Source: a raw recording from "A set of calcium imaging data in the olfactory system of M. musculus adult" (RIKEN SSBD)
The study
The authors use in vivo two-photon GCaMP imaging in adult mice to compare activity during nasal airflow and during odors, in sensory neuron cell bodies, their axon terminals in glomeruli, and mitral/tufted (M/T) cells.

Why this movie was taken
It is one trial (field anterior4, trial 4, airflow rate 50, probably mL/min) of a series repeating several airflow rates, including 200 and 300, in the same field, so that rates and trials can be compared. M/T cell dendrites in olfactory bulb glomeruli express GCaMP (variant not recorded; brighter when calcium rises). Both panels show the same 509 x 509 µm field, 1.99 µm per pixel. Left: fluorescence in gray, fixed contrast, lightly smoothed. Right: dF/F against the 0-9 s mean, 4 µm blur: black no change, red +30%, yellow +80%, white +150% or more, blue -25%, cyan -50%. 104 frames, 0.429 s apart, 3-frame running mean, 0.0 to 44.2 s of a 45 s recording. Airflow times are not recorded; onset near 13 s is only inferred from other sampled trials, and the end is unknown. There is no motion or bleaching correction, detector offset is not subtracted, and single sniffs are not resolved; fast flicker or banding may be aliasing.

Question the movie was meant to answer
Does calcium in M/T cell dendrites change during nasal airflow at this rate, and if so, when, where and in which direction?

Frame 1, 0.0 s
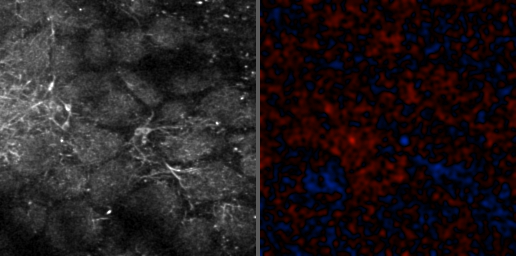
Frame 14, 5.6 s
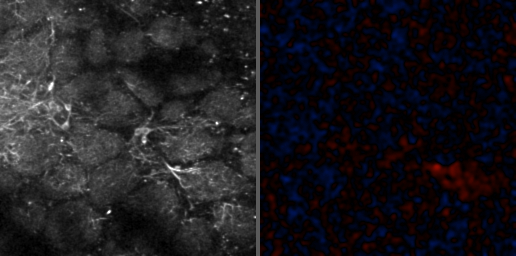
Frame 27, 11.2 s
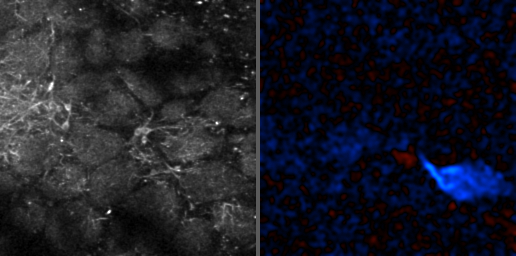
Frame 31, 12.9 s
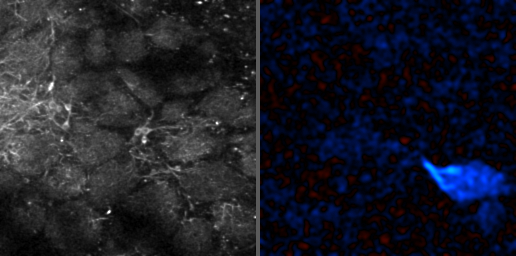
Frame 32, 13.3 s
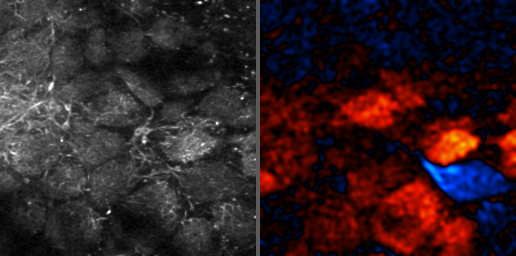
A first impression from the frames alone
Glomeruli that fluctuate most before airflow are the ones left suppressed afterwards. Seen: the coherent glomerulus-sized swings before 13 s are mostly in these three units. The rounded one is low at 0 s, raised at about 2-4.7 s, low at 6 and 8.6 s. The forked one is low at 0.9 s, raised at 3.9-7.3 s, low from 8.6 s. The patch dips and rises more weakly. The same units form the clearest sharply bounded losses after the shared response. The notes treat the early 'distant glomerulus' and the later 'rounded glomerulus' separately, but they occupy the same place. Inference: airflow may remove ongoing, probably breathing- or burst-driven, activity, so a glomerulus can fall only if it had activity to lose. Suppression would then reflect resting state as much as lateral inhibition. One trial and three units make this a hypothesis; spontaneous drift in unstable glomeruli is the main alternative.

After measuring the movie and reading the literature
Restless glomeruli dim most while air flows
In one patch of a mouse's olfactory bulb, glomeruli whose signal wavers more before an air puff tended to dim more during it in 6 of 6 recordings, but the most striking "suppressed" glomerulus in this movie had already gone quiet on its own several seconds before the puff.

First, what failed or could not be tested. There was no trial without airflow, no respiration trace and only one field, so quiet parts of the same movies are the only control. And the showpiece is misleading: the forked glomerulus declined from about 7 s and was at its low level by 12.9 s, before the field responded. Measured from just before the response, its late change is +7%. Its persistent blue is largely a spontaneous high state caught in the 0-9 s reference, the only such pre-onset fall in 168 unit-trials.

The description is otherwise numerically right. Forked, rounded and patch rank first to third of 28 units in pre-onset variability and in late loss against the display baseline.

The general idea fares better. Variable glomeruli tended to dip more at 18-23 s in 6 of 6 movies. At rate 50 the relation averaged rho -0.67, survived detrending, held across separate trials and was near zero on average at quiet pseudo-onsets, though single quiet comparisons reached -0.51. Unselected tiles show it more weakly (-0.40, against +0.05 and +0.12 in quiet), and skipping overlapping averaged frames leaves -0.65. So neither my outlines nor the averaging made it. At 200 and 300 lingering excitation contributes. It is mainly an airflow-window effect: afterwards it is weak or reversed in individual trials.

Starting level matters too, but less decisively than the pooled figure suggests. Pooled within units, level predicts loss (r -0.76; -0.67 from an earlier, non-overlapping window; -0.20 and -0.32 in quiet). Yet by count the sign is negative in 20 of 28 units at airflow and 22 of 28 in quiet, and without four dramatic units the earlier-level value is -0.32. The pooled strength therefore comes from a few units: forked fell from 30 to 20 and 20 to 16 when high, about one unit when near 14; patch began at 16-22 and ended near 11-12; the small upper-right unit ended at 6.7-6.9. A true reset, halving the spread between trials, appears in 3 of 7 suppressed units, and rounded does the opposite.

A floor effect is the best reading and not a surprising one. Odor-inhibited juxtaglomerular cells were continuously active in 7 of 7 cases (PMC3578271), basal glomerular activity permits graded decreases (PMC13116878), and suppressed M/T signals usually accompany reduced glutamate drive (PMC8059884). Lateral inhibition, loss of sensory drive and breathing remain untested. What is left as new is the correlation itself, for airflow in M/T dendrites, in one field; the likely source paper could not be read.

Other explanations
1. Baseline choice plus spontaneous drift. FOR: forked in the main trial fell before onset. AGAINST: only 1 of 168 unit-trials shows such a pre-onset fall, whereas patch, rounded and small drop during airflow in 4 of 4 rate-50 trials. True for forked in this trial: about 95%; as the whole story: about 15%.
2. Inhibition that selects units regardless of resting activity. FOR: suppression is unit-specific (split-half reliability 0.87, above CV reliability 0.57). AGAINST: loss is larger when the unit starts higher, though the per-unit count is not airflow-specific. It can coexist with a floor; imaging cannot separate inhibition from reduced sensory drive. As main determinant: about 25%.
3. Tail of excitation: excited stable units stay high. FOR: likely for much of the 200 and 300 correlation. AGAINST: at rate 50 it persists in the weakly responding half (-0.63) and the strong half (-0.76), and after partialling out peak response (-0.48).
4. Processing, bleaching or motion. The 3-frame mean smooths but does not create the relation (every third frame -0.65); 0-9 s normalisation did create forked's late loss. Offset 0, 4 or 8 changes rho little (-0.67 to -0.70). Hand outlines inflate it: tiles give -0.40. Bleaching or slow drift may explain the general mild late loss, but patch recovers 70% by 27.0 and 27.5 s in two trials. About 5% for the unit-specific part.

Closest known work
Nearest: PMC3578271 (Homma 2013; opened passages). It hypothesised that inhibited juxtaglomerular cells are continuously active cells silenced by odor; all 7 tested were continuously active, median firing decrease 88%. Same principle; differs in cell class and odor rather than airflow. What is left: the statistical link, in M/T dendrites, between resting variability and the airflow dip.
PMC13116878 (Fink 2026; opened passages): glomerulus-specific basal activity map in awake mice, partly driven by airflow and cholinergic input; high-basal glomeruli fluctuate; states that basal activity permits graded decreases. Mixed labelling; no correlation of fluctuation with airflow suppression in the passages read.
PMC8059884 (opened passages): suppressive M/T calcium signals nearly always accompany reduced glutamate drive, and inhalation can cut ongoing glutamate; a mechanism other than lateral inhibition.
PMC11908152 (opened passages): odor-driven excitation and suppression in awake M/T glomeruli; its model lets spontaneously active input be suppressed by interglomerular inhibition. Odor, not resting variability.
PMC3027679 (abstract only): nasal flow reshapes bulb odor responses in rat.

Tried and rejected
The main trial's forked glomerulus as evidence for suppression: rejected, fall precedes onset. Lasting suppression predicted by variability in every trial: rejected, weak or reversed at 30-44 s by trial, though the rate-50 mean keeps -0.45 at 35-44 s. Within-unit variance as trial predictor: rejected (r -0.10). A reset in all suppressed units: rejected, 3 of 7 halve their spread and rounded widens. Level dependence as a per-unit signature of airflow: rejected, 20 of 28 against 22 of 28 in quiet. Brightness as confound: rejected (partial rho -0.73). Drift in the baseline: rejected (-0.68 detrended). Motion: small in the 50 trials, up to about 0.9 px in 300_3. Breathing as the cause of the swings: not testable.

